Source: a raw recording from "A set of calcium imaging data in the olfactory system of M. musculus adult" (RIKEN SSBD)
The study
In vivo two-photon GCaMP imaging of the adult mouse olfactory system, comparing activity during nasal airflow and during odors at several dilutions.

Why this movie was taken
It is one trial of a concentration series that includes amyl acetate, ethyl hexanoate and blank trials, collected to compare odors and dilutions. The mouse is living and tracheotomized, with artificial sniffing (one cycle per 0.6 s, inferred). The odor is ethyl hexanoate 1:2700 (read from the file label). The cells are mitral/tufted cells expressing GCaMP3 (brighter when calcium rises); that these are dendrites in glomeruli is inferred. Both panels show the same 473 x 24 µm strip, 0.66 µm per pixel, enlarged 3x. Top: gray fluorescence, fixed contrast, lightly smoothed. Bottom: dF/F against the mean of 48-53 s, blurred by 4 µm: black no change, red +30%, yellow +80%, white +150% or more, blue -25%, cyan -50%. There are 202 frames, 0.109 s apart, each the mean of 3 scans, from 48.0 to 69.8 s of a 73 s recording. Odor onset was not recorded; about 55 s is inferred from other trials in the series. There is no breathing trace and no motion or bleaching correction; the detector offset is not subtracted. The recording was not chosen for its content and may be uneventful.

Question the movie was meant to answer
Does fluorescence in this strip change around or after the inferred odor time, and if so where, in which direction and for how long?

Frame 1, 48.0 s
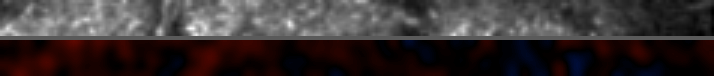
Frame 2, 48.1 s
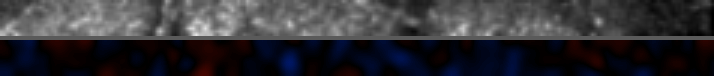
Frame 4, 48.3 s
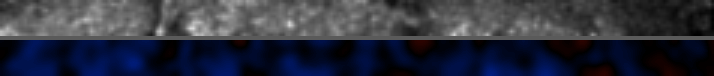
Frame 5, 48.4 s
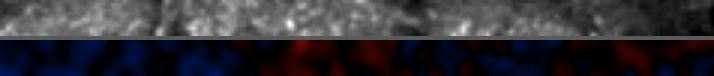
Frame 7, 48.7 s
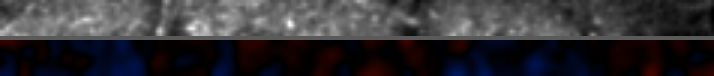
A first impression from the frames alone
Order in the pre-odor sniff rhythm matches the sign of the later odor response. Before the odor, tufts past the second gap and in the middle crest about one frame before those at the well-labelled end and past the first gap. During the odor, the two early-cresting regions lose their pulses and go 4-6% low, and the two late-cresting regions are excited. The notes report both facts but do not connect them. Glomeruli are known to differ in sniff phase. A link between airflow phase and odor sign could mean that early, airflow-sensitive sensory inputs are the ones this ester withdraws, or that early- and late-phase regions form two inhibitory groups. With only four regions it may be coincidence, and a one-frame lag is near the sampling limit.

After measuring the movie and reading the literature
Sniff timing order is real; sign link fails
Patches of one strip of mouse olfactory bulb pulse with each sniff in an order that repeats in all five recordings opened, but the order does not fix whether a patch is excited or quietened by odor: one early patch fell with one odor and rose strongly with another.

The claimed rule fails the test that matters most: in 2 of 4 odor trials the early middle region is excited, not suppressed, and the blank shows the same sign pattern with no odor. What holds is the timing.

Before odor, labelled regions brighten once per artificial sniff, at 1.67 Hz. Relative to the region past the second gap (D), the middle (C) lags by 24 ms, the well-labelled end (A) by 76 ms and the region past the first gap (B) by 108 ms. D is earliest, C second and B latest in 5 of 5 trials. The C-A gap is under a frame and narrows to 17 ms in the blank, but planted lags are recovered to about 9 ms. The dark gap hardly pulses, lateral shift is tiny, and the order is neither monotonic along the strip nor dependent on row. Averaging three scans cannot add a lag between regions in the same frame. Axial movement was not measurable.

In this trial A and B rise by 24 and 28%, and C and D fall by 8.5 and 13.6%. Pulses in C and D shrink to about a third; those in A and B grow by half. The fall in C barely exceeds the lowest blank window (-7.0%); that in D clearly does.

With amyl acetate 1:100 and 1:300, C rises by 53 and 15% although its lag is unchanged at 35 and 25 ms. All four sub-bins of C do the same. Evidence on the other side must be weighed: D falls in 4 of 4 odor trials, and 22 of 24 region-trials have the rule's sign, including 6 of 6 in each 1:2700 trial. But the same six regions are counted repeatedly, the blank also scores 6 of 6, and slow change in the blank correlates with sniff order anywhere from -0.89 to +0.83. Late in the odor, A also falls below baseline in two amyl acetate trials.

I conclude that, in this strip of one mouse, odor-free timing is stable but does not by itself fix response sign. A weak-odor version is not excluded. That receptor affinity or odor-specific inhibition sets the sign is inference and was not tested.

The nearest paper I opened, PMC7378796, uses baseline sniff phase to sort mitral from tufted cells, which differ in odor responses; the comparison here is between neighbouring regions. PMC8059884 ties suppression to reduced glutamate drive. The probable source, Iwata et al. 2017, was not readable, so I cannot say whether it tests this link.

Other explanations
1. Weak-odor rule: early regions are suppressed unless strongly driven. For: both 1:2700 odor trials match 6 of 6 by sign; D falls in 4 of 4; pulse ratio in C 0.30 and 0.60 against 0.88 in the blank. Against: C at amyl acetate 1:2700 is within blank range, and the blank itself matches. About 10%.
2. Two co-fluctuating groups, through internal state or slow focus drift. For: blank C-D r 0.70, A-G r 0.85. Against: A-B-E-G correlations vary from 0.30 to 0.85, D-E is 0.32, odor changes in D exceed the blank, and the pulse collapse is absent in the blank. It may contribute to the apparent link; about 8% as the sole cause.
3. Scan skew, lateral motion or light artefact. Against: V is flat, lag is not monotonic in x, shift below 0.1 px. About 2%; axial motion could not be measured.
Mechanism of the suppression (withdrawn sensory input against lateral inhibition) cannot be separated here.

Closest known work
Nearest opened: PMC7378796 (passages). Same: baseline sniff phase sorts cells that then differ in odor excitation and inhibition. Differs: it sorts mitral from tufted cells, not neighbouring glomeruli. What is left as new is only the tested, and here failed, phase-to-sign link between regions of one strip.
PMC8059884 (passages): suppression accompanies reduced glutamate drive; no baseline-phase link in what I read.
PMC6597857 (passages): detecting suppression depends on baseline activity.
PMC12236928 (passages): mitral/tufted cells of glomeruli that an odor activates early are excited; inhibited ones have later, broad ranks. It concerns odor latency, not odor-free phase.
PMC11908152 (passages): some mitral/tufted glomeruli switch from suppression to excitation with concentration. C may resemble this for amyl acetate, but its 1:2700 fall is within blank range.
PMC13116878 (passages): cites airflow responses in about 50% of sensory and 80% of mitral glomeruli.
PMC5179112, PMC3027679 (passages): respiration and airflow shape responses; no such link in what I read.

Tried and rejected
Tests the claim needs. Timing stable across trials: passed, 5 of 5. Lag beyond noise, scan and lateral motion: passed. Sign follows phase across odors: failed, 2 of 4 odor trials. Pattern absent in blank: failed by sign. Not possible here: unaveraged scans, other mice and more glomeruli, sensory-axon recordings, other ethyl hexanoate dilutions, repeats.
Not used as proof: spatial-bin correlation (rho 0.82 in the main trial, but 0.74 in the blank, bins not independent) and six-region permutation p values (the blank reaches 0.83-0.89).
Raw-data handling: averaging three scans adds no lag between regions that share a frame; planted lags were recovered. Gamma was inverted; the unsubtracted offset changes percentages, not timing or sign. The strip excerpt limits the sample to a few regions, which could itself produce the match.

